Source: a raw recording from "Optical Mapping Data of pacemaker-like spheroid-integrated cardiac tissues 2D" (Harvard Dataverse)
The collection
Calcium optical mapping of engineered neonatal rat ventricular cardiomyocyte tissues (sink) joined to pacemaker-like spheroids (source). Four 2D recordings compare source/sink pairings; two 3D samples were each recorded four times in succession.

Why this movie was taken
It is the last of four repeats of 3D sample S3_1, begun about 126 s after the first. Genetic modification and treatment are unrecorded. The tissue is a rounded rectangle with a neck and tab at right, the inferred spheroid site. Left: raw fluorescence (gamma 0.8). Right: dF/F of the same field, black 0 to white 0.3; brighter means higher calcium. Indicator and pixel size are unknown. The excerpt covers 15 to 19 s of a 30 s, 200 Hz recording: 400 frames, 10 ms apart, each averaging two camera frames, cropped and enlarged 2x. No stimulus is recorded (inferred unpaced). dF/F uses Gaussian smoothing and a running 3 s 10th-percentile baseline, without camera-offset subtraction. There is no motion correction, so movement can alter dF/F at edges; glow outside the tissue is probably scattered light.
Question the movie can address (no specific one is stated): does calcium change in the tissue during these 4 s, and if so, when, where and in what pattern?

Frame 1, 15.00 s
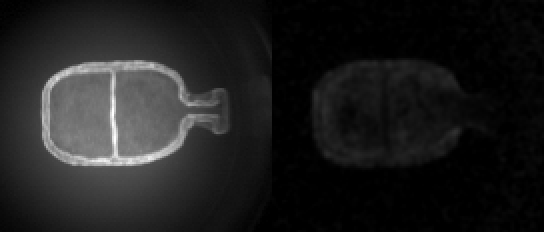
This is an engineered sheet or slab of neonatal rat ventricular myocytes, the sink, with a neck and tab where a pacemaker-like spheroid, the source, was probably placed. In such tissue, a pacemaker cell that depolarises spontaneously passes current through gap junctions to its neighbours. If that current outweighs the load of the quiescent muscle, each myocyte fires, L-type channels admit calcium, ryanodine receptors release more from the sarcoplasmic reticulum, and SERCA and Na/Ca exchange then clear it. A narrow neck should ease this mismatch at first, but where it opens into the broad body a few cells must excite many, so conduction could fail there. The recording can show whether calcium rises without a recorded stimulus, and whether it starts at the neck or elsewhere.

The tissue is now at or near diastole. dF/F is only about 2% in the body and weaker still in the neck and tab, with no wavefront. The faint residue could be the tail of an earlier transient, or simply an offset from the low-percentile baseline. The rim is bright in raw fluorescence and also carries slightly more residue than the interior, so it probably is living, perhaps thicker, muscle. The crossbar is the brightest raw structure yet carries less residue than its surroundings, so most of its light is probably static, from dye-holding scaffold or similar material, rather than from calcium.

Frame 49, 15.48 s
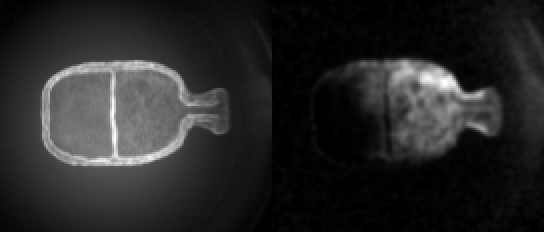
The tab has fired spontaneously and is now driving the body. Calcium first creeps up along the tab's outer bar, from about 15.31 s, reaching only about 1.4% dF/F in roughly 90 ms while everything else is at diastole. A steeper rise then starts at the tab's upper corner from about 15.37 s, is clear there by 15.40 s, and moves into the upper arm. It enters the neck mouth at about 15.44 s, as the bar itself at last rises steeply and shortly before the lower arm does. The bar is therefore active first but weakly, and the full transient seems to start at the corner and run both inward to the muscle and back down the bar. Slow depolarisation or local calcium release in poorly synchronised pacemaker cells could give such a foot, but calcium alone does not say which.

By 15.48 s the transient fills the neck and the near half and starts to cross the crossbar, leading along the upper side, while the far end stays dark. The neck's expansion did not block this beat: the source current brought the broader muscle to threshold, and regenerative firing through gap junctions probably carries it on.

Before this, the faint signal everywhere decayed to nothing by about 15.25 s, so it was more likely the tail of an earlier transient than a fixed offset. The crossbar's weak dF/F again suggests static fluorescence; the brightest patch, at the upper shoulder, may partly reflect contraction.

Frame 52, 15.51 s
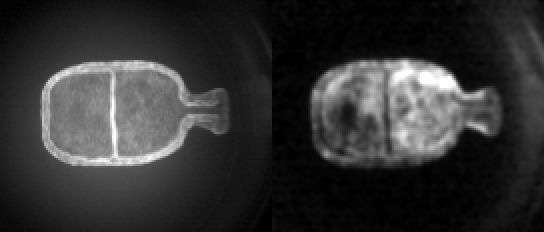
The whole muscle has now been captured by the beat: the wave has crossed the crossbar and reached the far end by 15.50 s, about 100 ms after calcium first clearly rose in the tab. The crossbar is therefore not a conduction barrier, and the myocytes on either side, or beneath it, are probably electrically continuous.

In the far half the front runs obliquely, from the upper crossbar and upper margin at 15.48 to 15.49 s towards the lower far quadrant. The lower border also glows thinly by 15.49 s, but apart from that outline, which slight tissue motion could produce, the lower muscle rises no earlier at its border than in its interior. Excitation that enters along the upper shoulder would spread in this way without needing any faster route round the margins.

A central patch stays dim, yet its signal climbs from about 2% to 3.5% dF/F between 15.50 and 15.51 s. Its cells are therefore being excited with the wave but produce less signal than their neighbours so far, perhaps because they are fewer or respond weakly.

The near half is still brightening, as calcium release continues after the electrical front has passed, while the tab changes little and is probably near its peak.

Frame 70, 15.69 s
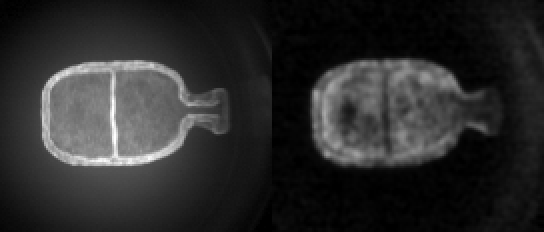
The muscle has finished its upstroke and is now relaxing, with calcium being cleared in roughly the order it rose. The far half catches up by 15.54 s and peaks around 15.54 to 15.58 s, most strongly along its end margin, while the near half is already fading by 15.57 s. By 15.69 s the body is at a little over half its peak and the far margin keeps the most signal. The tab's interior, whose transient is only about half as large as the body's, is down to about 40% of its own peak. The fall is slower than the rise, as expected if release is abrupt and SERCA, helped by Na/Ca exchange, then removes calcium gradually. No second wave appears, so nothing suggests re-entry.

The central patch of the far half stays dim through peak and decay, reaching about 6% dF/F where its surroundings reach 16% or more. It reaches half of its own peak at about 15.51 s, together with the end margin, so it is not simply activating late. Its cells are probably fewer or respond weakly. Extra static fluorescence is unlikely, because the patch is no brighter than its neighbours at rest.

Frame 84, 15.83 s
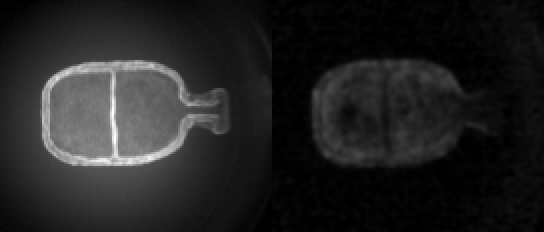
The muscle is still clearing calcium and is now approaching diastole. dF/F in the body falls steadily to a little over 40% of its 15.69 s level, and the drop slows as it gets lower. That is what pumping by SERCA and Na/Ca exchange would produce, since both remove less calcium as its concentration falls, although indicator kinetics may also shape the tail.

The myocytes fade in place with no moving front. The far margin stays about 1.5 times as bright as the near half even as the absolute gap shrinks, as expected if both regions decay at nearly the same rate after unequal peaks and a fixed conduction delay. The tab and neck interior are down to about a sixth of their own peak, a little ahead of the body, and have not fired again. The dim central patch keeps its position and fades at the same rate, as expected for a fixed local difference in response.

The remaining glow resembles the state at 15.00 s but is still nearly twice as bright. If that earlier glow was a previous beat's tail, the interval must be longer than about 0.83 s, with the tab next due some time after 16.23 s.

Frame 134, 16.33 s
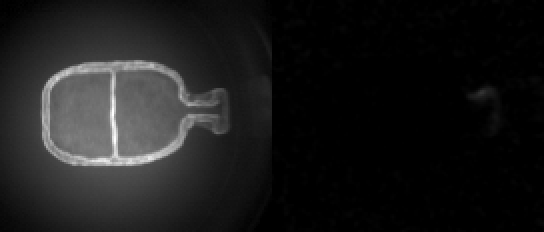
The tab has begun a second spontaneous beat while the body is still at diastole, so the source is again firing ahead of the muscle it drives. The body's transient fades evenly to baseline by about 16.16 to 16.25 s, and the myocytes then stay quiet, which should leave them recovered and excitable.

Calcium in the tab's outer bar lifts off baseline at about 16.23 s and creeps up to about 1.5% dF/F by 16.33 s. The upper corner joins from about 16.28 s and overtakes it, and by 16.33 s the signal is strongest there and in the upper arm leading to the neck. The corner becomes clear about 0.92 s after its first-beat counterpart, or about 65 beats per minute, and a repeated origin favours a fixed pacemaker over a chance ectopic beat.

The weak rise in the bar thus precedes the strong rise by some 100 ms, again starting before any other part of the tissue. In sinoatrial cells, local calcium releases occur in late diastole and help drive depolarisation (PMC5612473), so something similar is possible here, as is slow recruitment of weakly coupled cells that fire a little out of step. The upper arm's lead matches the first beat's upper-side lead in the body, suggesting a preferred exit route, though motion or cell density could exaggerate it.

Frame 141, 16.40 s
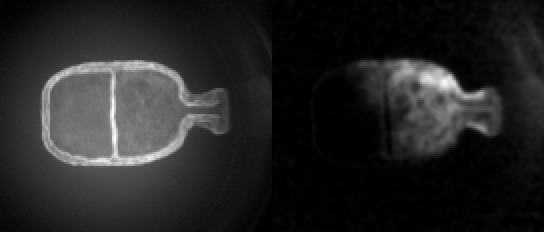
The second beat has left the neck and captured the near half, again entering along the upper side, so the source has overcome the muscle's load on both observed beats. From 16.33 to 16.35 s, calcium strengthens in the upper arm while its leading edge barely advances. The front then turns onto the upper shoulder at 16.36 s and sweeps most of the near half by 16.40 s, crossing the crossbar at its upper end.

That slow exit followed by faster spread fits source-sink mismatch: myocytes at the neck mouth probably take longer to reach threshold because they share current with many resting neighbours, although calcium rise lags voltage. The lower arm becomes clear only by 16.38 s, after the upper, which makes a preferred upper exit more convincing than edge motion alone.

Small dim spots in the near half probably mark sparse or weakly responding cells that the wave passes around. The faint outline along the unexcited far margin is more likely passive tugging by contraction than calcium.

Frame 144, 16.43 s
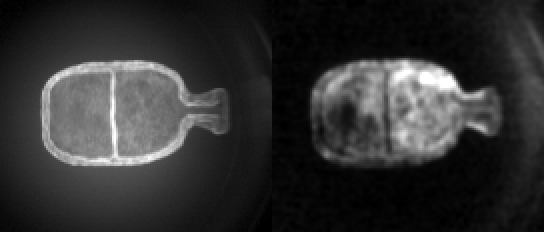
The second beat has now captured almost the whole muscle. The wave crosses most of the far half in about 30 ms, reaching the far end roughly 100 ms after calcium became clear in the tab, much as in the first beat. Such similar timing suggests the myocytes had regained excitability during diastole and that the same coupled pathway carried both beats.

The front runs obliquely. By 16.41 s calcium rises beside the upper crossbar and along the upper margin towards the far corner; by 16.42 and 16.43 s the lower interior and lower border follow, with no clear lead of border over interior. This again fits a single front that entered from the upper shoulder, rather than excitation running round the rim and closing inward. The central patch is again dimmest, supporting a fixed local deficit, while the still-dark strip at the far end may be late activation or motion.

Behind the front, near-half myocytes keep brightening as calcium release continues.

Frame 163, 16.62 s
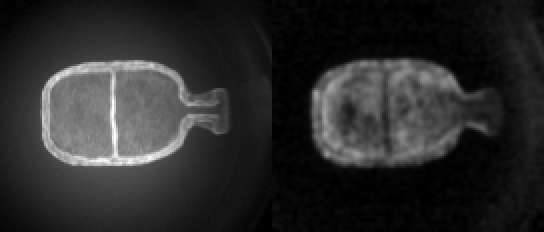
The second beat has reached its calcium peak and the muscle is already relaxing, with clearance again following the order of activation. The strip at the far end, still dark at 16.43 s, brightens strongly by 16.46 s and becomes one of the brightest regions at about 16.49 s, so it was mainly activating late rather than being tugged.

The dim zone in the far half also shrinks over those 30 ms to a compact core, which stays weakest through peak and decay. Late arrival therefore explains its outer part, while the core probably has fewer or weakly responding cells.

The near half fades from about 16.49 s and the far margin from about 16.52 s. By 16.62 s the body is down to about 54% of its peak, as expected once SERCA and Na/Ca exchange outpace release. The tab's interior has fallen to about 40% of its own smaller peak. The tab's lower arm still shows a bright edge, but this needs neither slow clearance nor contraction: its transient is about as large as the upper arm's, starts nearly 40 ms later and lasts no longer at half height, so it simply fades later. No new wave appears, so the beat ends without re-entry.

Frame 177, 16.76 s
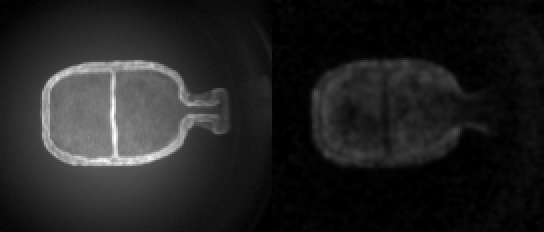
The muscle is clearing the second beat's calcium and nearing diastole, with no sign of a new beat from the tab. dF/F falls smoothly throughout the body, to about 43% of its 16.62 s level, and the myocytes fade in place without a moving front. That fits each cell pumping its own calcium back into the sarcoplasmic reticulum and out across its membrane.

About 0.43 s after calcium became clear in the tab, the body is nearly as dim as at the same phase of the first beat, so clearance looks similar from beat to beat. The dim far-half core and small near-half spots hold their positions while their contrast shrinks, as expected for fixed local differences in response.

The lower arm's thin edge outlasts the tab interior but fades alongside the body, at about the same rate as the upper arm and interior of the tab. Its persistence therefore reflects its later and larger transient, not slower calcium removal. If the interval holds, the tab should fire again near 17.2 to 17.3 s.

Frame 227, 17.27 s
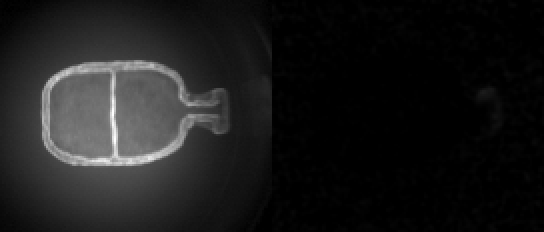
The tab has started a third spontaneous beat, within the predicted window, while the muscle it drives rests at diastole. The body's residual calcium falls ever more slowly and reaches baseline by about 17.10 s, roughly 0.77 s after the tab led the second beat, much as after the first. The lower arm's edge signal has also gone by then, along with the rest of that beat.

Calcium in the tab's outer bar begins to creep up at about 17.17 s, first towards its lower end. By 17.27 s it forms a weak crescent along the bar, at about 1.3% dF/F, now strongest at its upper corner where the upper arm begins. The body is still dark, so nothing has yet left the tab. The same faint start, some 100 ms before the strong rise, preceded the second beat, so it is a regular part of the cycle, with the bar upstream of the upper arm. Cells that recruit one another slowly, or that release calcium late in diastole, could both produce it. Calcium reaches this stage in the corner about 0.95 s after the second beat, as expected of a fairly regular pacemaker.

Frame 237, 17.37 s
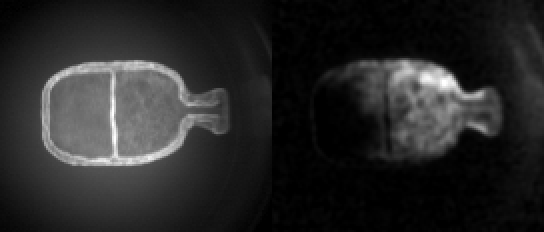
The third beat has escaped the tab and captured the near half, so the source has overcome the muscle's load on all three observed beats. Calcium moves from the bar's upper corner into the upper arm, where its leading edge barely advances from 17.29 to 17.30 s. It then reaches the neck mouth at 17.32 s and spreads quickly along the upper shoulder by 17.34 s. The bar's own steep rise comes after the upper arm's, as if the full transient spreads back from the corner as well as forward. Repetition of the pause strengthens the source-sink explanation, although slow coupling within the arm could also contribute.

The lower arm is clear only by 17.34 s, confirming the preferred upper exit. By 17.37 s the wave fills the near half around the same small dim spots and enters the upper far half, while the lower far half remains unexcited.

The near half rises about 0.96 s after its second-beat counterpart, against 0.93 s between the first two, and the tab's corner shows the same change. The exit from upper arm to neck mouth takes about 30 ms each time, so it is the pacemaker itself that varies slightly in rate.

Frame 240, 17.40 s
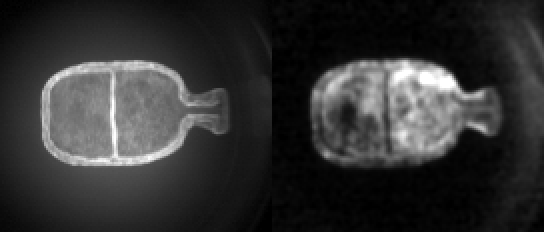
The third beat has now captured nearly the whole muscle, completing a third transfer of excitation from the tab to the far end. Calcium runs ahead along the upper margin to the far corner by 17.38 s, while the lower border is only just rising. By 17.39 s most of the lower interior and far margin respond together, too quickly for 10 ms sampling to resolve a narrow front there. The lower part of the far margin fills last, by 17.40 s, again making the end strip late rather than unexcitable.

The far half takes about 30 ms to cross, as in the second beat. The longer interval between beats therefore arose in the source, since both the exit from the tab and conduction through the body took the same time as before.

The compact core is dimmest for the third time, supporting a fixed deficit in response. A weaker dim patch beside the lower crossbar rises in step with the rest of the far interior, so it too seems to respond less rather than late. Near-half myocytes also keep brightening as release continues, while the tab changes little.

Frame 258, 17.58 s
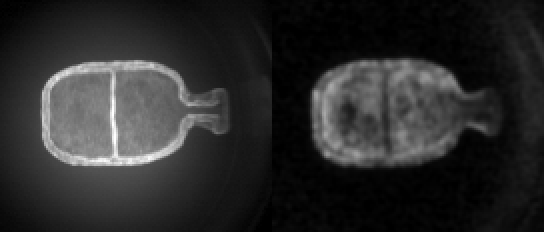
The third beat passes its calcium peak and the muscle begins to relax, as clearance by SERCA and Na/Ca exchange overtakes release. The late-firing end margin brightens steeply from 17.40 to 17.43 s and peaks around 17.46 s, when the near half is already fading. By 17.58 s the whole body is down to about 56% of its peak, the end margin keeps more signal, and no new front appears, so this beat also shows no re-entry.

The patch beside the lower crossbar brightens only modestly and stays weak through peak and decay, as expected if its cells respond less. The compact core is about as bright as its neighbours in raw fluorescence at rest but rises much less at the peak. That argues against extra static dye, which would brighten it at rest, and gives no hint of missing tissue either, so weakly responding myocytes, or other dye-loaded cells in their place, are the likelier explanations.

The tab's interior has fallen to about 40% of its own small peak, while its lower arm again keeps a bright edge. Recurrence makes this a beat-linked feature, and the arm's later start, with a duration no longer than the upper arm's, is enough to explain it.

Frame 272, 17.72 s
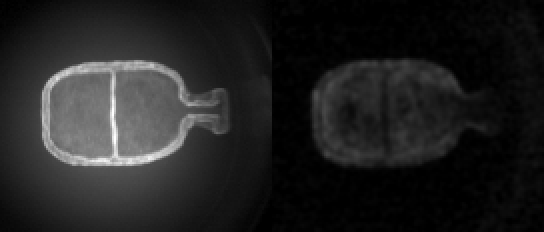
The muscle is clearing the third beat's calcium and nearing diastole, and the tab has not fired again. From 17.58 to 17.72 s dF/F falls smoothly to about 42% throughout the body. The myocytes fade in place with no moving front, and the steepest loss comes early, as expected when SERCA and Na/Ca exchange slow as calcium falls.

The dim core, the patch beside the lower crossbar and the near-half spots all keep their places while bright and dim regions fade together, with decay constants close to 155 to 160 ms in the core, the patch and the far margin alike. These areas thus differ mainly in how much calcium signal they produce, rather than in how fast they clear it.

The lower arm's edge again outlasts the tab interior and fades with the body, as its later and larger transient would predict. If the 0.93 to 0.96 s interval holds, calcium should become clear in the tab again around 18.2 s.

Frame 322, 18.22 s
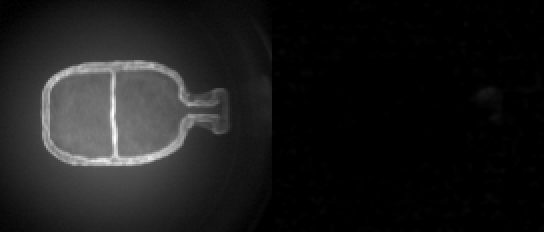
The tab has started a fourth spontaneous beat, close to the predicted time, while the muscle it drives rests at diastole. The body's myocytes clear the third beat's calcium ever more slowly and reach baseline by about 18.05 s, some 0.78 s after the tab led that beat. Their contrasts fade in place, and the lower arm's edge fades with them, much as before.

At 18.22 s calcium is up in the tab's upper corner and outer upper arm, and more weakly down the bar, with nothing yet in the neck mouth or body. The interval is about 0.95 s, so the source keeps a nearly steady rhythm, probably set by spontaneous depolarisation that a calcium signal cannot show.

The slow foot in the bar returns, but it is shorter and weaker this time. A hint appears in the bar's upper part at about 18.14 s, and the rise is clear only from about 18.18 s, just before the corner joins. The foot therefore accompanies every observed beat, while its length varies, perhaps because different cells within the bar lead on different beats.

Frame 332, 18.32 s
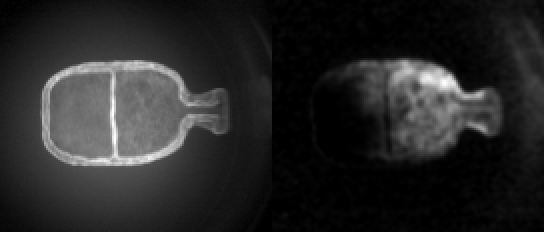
The fourth beat has escaped the tab and captured the near half, so the source has overcome the muscle's load on all four observed beats. Calcium strengthens along the upper arm from 18.22 to 18.25 s while its leading edge barely advances. It then enters the neck mouth at 18.27 s and runs quickly along the upper shoulder by 18.29 s. The stall lies close to where the neck widens, which favours source-sink mismatch over slow coupling throughout the arm, although spatial smoothing blurs the edge.

The lower arm becomes clear only by 18.29 s, together with the body cells at the mouth, so excitation may reach it partly from the neck as well as from the bar.

By 18.32 s calcium fills the near half around the same dim spots and enters the upper far half. This stage comes about 0.95 s after its third-beat counterpart, matching the interval between starts in the tab, so the exit delay changed little between these beats.

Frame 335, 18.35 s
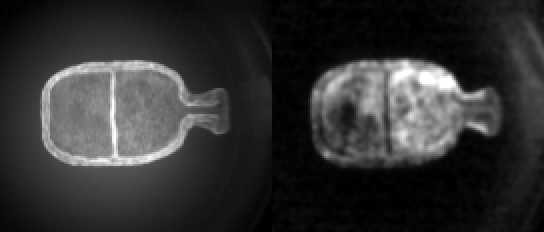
The fourth beat has now captured nearly the whole muscle, so all four observed beats have passed from the tab to the far end. Calcium reaches the upper far corner by 18.33 s, with only a faint rise along the lower border. The lower interior and much of the far margin then rise almost together by 18.34 s and strengthen by 18.35 s. This fits one fast oblique front arriving from the upper crossbar, with the latest cells just inside the lower far margin; 10 ms sampling leaves no need for a second route.

The far half again takes about 30 ms to cross, as in the second and third beats. That steadiness suggests the myocytes recover fully between beats and that conduction through the body contributes little to the variation in interval.

The compact core and the patch beside the lower crossbar are dim again, supporting fixed weak responses. A narrow dark strip remains just inside the lower far margin, either cells still activating or contraction shifting that bright edge. Near-half myocytes keep brightening as release continues.

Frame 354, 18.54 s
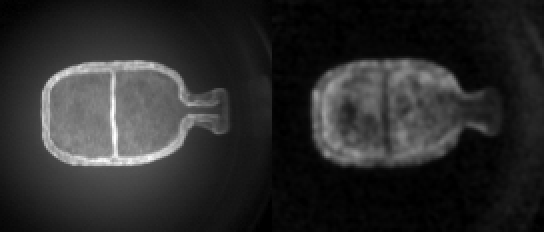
The fourth beat passes its calcium peak and the whole muscle is relaxing, as uptake by SERCA and export by Na/Ca exchange overtake release. The far half, still rising at 18.35 s, brightens steeply by 18.38 s, and its end margin peaks around 18.41 s, when much of the near half is already beginning to fade. By 18.45 s both halves are falling, and by 18.54 s the body is at about 54% of its peak, with the end margin about half as bright again as the near half. No new front appears, so none of the four beats shows re-entry.

The dark strip inside the lower far margin mostly fills by 18.38 s, so those cells were mainly activating late. A thin dark line remains there through decay, more like the crossbar: probably static rim fluorescence or few responding cells, rather than delay.

The compact core and the patch beside the lower crossbar stay weak throughout. The tab interior is at about 40% of its own small peak, while its lower arm keeps its beat-linked bright edge, again because that arm fires later than the upper one and with a larger transient than the interior.

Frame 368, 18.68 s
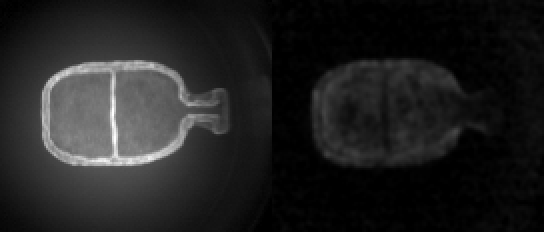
The muscle is clearing the fourth beat's calcium and nearing diastole, and the tab has not fired again. From 18.54 to 18.68 s dF/F falls smoothly to about 41% throughout the body, with no moving front, as expected if each myocyte returns its own calcium to the sarcoplasmic reticulum through SERCA and exports some by Na/Ca exchange. About 0.46 s after the tab led, the remaining signal resembles that of earlier beats at a similar phase. Peaks and decay constants are also the same within a few percent, so calcium handling shows no slowing, build-up or alternation over four beats.

The compact core, the patch beside the lower crossbar and the near-half spots keep their places as bright and dim regions fade together, again pointing to differences in signal size more than in clearance rate. The lower arm's edge outlasts the tab interior once more, as its later and larger transient predicts.

If the roughly 0.95 s interval holds, the tab should next fire near 19.2 s, after this excerpt ends.

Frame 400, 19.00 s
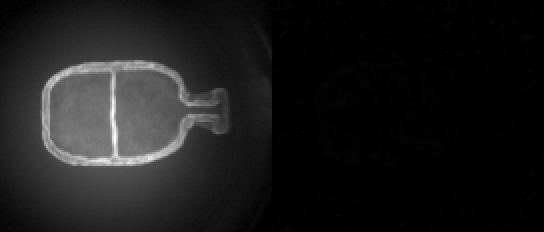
The muscle has finished clearing the fourth beat's calcium and now rests at diastole, with the tab quiet too. The body's myocytes fade in place ever more slowly, reaching the noise level at about 18.95 to 19.00 s, roughly 0.75 s after the tab led. The lower arm's edge fades with them, and the dim spots vanish with their surroundings. No calcium rise appears in the body between beats, so I see no sign of spontaneous release or ectopic firing there; the only diastolic rise is the slow foot in the tab's outer bar before each beat.

Over these 4 s the tab led four beats about 0.94 to 0.95 s apart, near 63 per minute, and each captured the whole muscle. The three intervals are about 0.93, 0.96 and 0.95 s. Tab and body agree on them to within about 10 ms, so the small variation is probably real and belongs to the source. This rhythm also places an earlier beat near 14.46 s, which fits the fading signal at 15.00 s. A fixed pacemaker in the tab, probably the spheroid, remains the best explanation, though calcium alone cannot identify its cells or ionic mechanism.

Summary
This engineered cardiac tissue behaves as a small source driving a large muscle sink, with no recorded stimulus. Each beat starts as a weak calcium rise along the tab's outer bar, 1 to 1.5% dF/F over roughly 50 to 100 ms. A steep rise follows at the tab's upper corner, clear at about 15.40, 16.32, 17.28 and 18.23 s, roughly every 0.94 s (about 64 per minute). It runs back down the bar and slowly along the upper arm, then fast over the upper shoulder, through the near half and across the crossbar. It reaches the far end about 110 to 130 ms after the corner. Gap-junction current and regenerative firing probably carry the wave, with L-type channels and ryanodine receptors supplying the calcium.

The myocytes keep brightening after the front passes. The far margin peaks last, at about 15.57, 16.50, 17.46 and 18.41 s. Calcium then falls in place, with a decay constant near 155 ms, to baseline roughly 0.75 to 0.8 s after the tab leads, as expected for SERCA and Na/Ca exchange. The muscle rests at diastole before each next beat, and again at 19.00 s.

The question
Yes: calcium rises four times, and the movie shows clearly when and in what order. The tab is active while the body is dark (15.40, 16.33, 17.27 and 18.22 s). The near half follows (15.48, 16.40, 17.37 and 18.32 s), then the far half (15.51, 16.43, 17.40 and 18.35 s) in an oblique front. All four waves capture the body, without failed beats, re-entry or visible ectopic firing. Intervals of 0.93, 0.96 and 0.95 s vary in the tab itself, while its exit delay stays near 30 ms. Three earlier recordings of this sample show the same order and amplitudes, at intervals of 0.87 to 1.11 s.

The cause is answered only partly. Tab-first order supports a pacemaker there, but calcium lags voltage, the spheroid's position is inferred, and unmodified ventricular cultures can also fire spontaneously, often from corners (PMC6864514). Its cells and ionic mechanism remain unknown.

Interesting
First, the bar's weak foot precedes every steep rise, before anything else in the tissue is active. It could be late-diastolic calcium release, known in sinoatrial cells (PMC5612473), or weakly coupled cells firing out of step. I am confident it recurs, unsure why. Simultaneous voltage and high-magnification calcium imaging of the bar, with ryanodine or an HCN blocker, would separate these.

Second, excitation slows in the upper arm and is slowest at its exit, at roughly a quarter of its speed in the body. The lower arm fires nearly 40 ms after the upper. Source-sink mismatch at the expansion could explain the slowing; so could weak coupling, since TBX18 pacemaker spheroids conduct slowly (PMC6864514). I am fairly sure of the pattern, less of its cause. Voltage mapping of tissues with different neck widths, with and without partial gap-junction block, and pacing from the far end would test it.

Third, a compact far-half core gives weak transients on every beat, in step with nearby cells and decaying at the same rate. Its resting fluorescence is ordinary, so extra static dye is unlikely, and weakly responding myocytes or non-myocytes are likelier. Ratiometric calcium imaging, then staining for nuclei, α-actinin and vimentin, would test this.

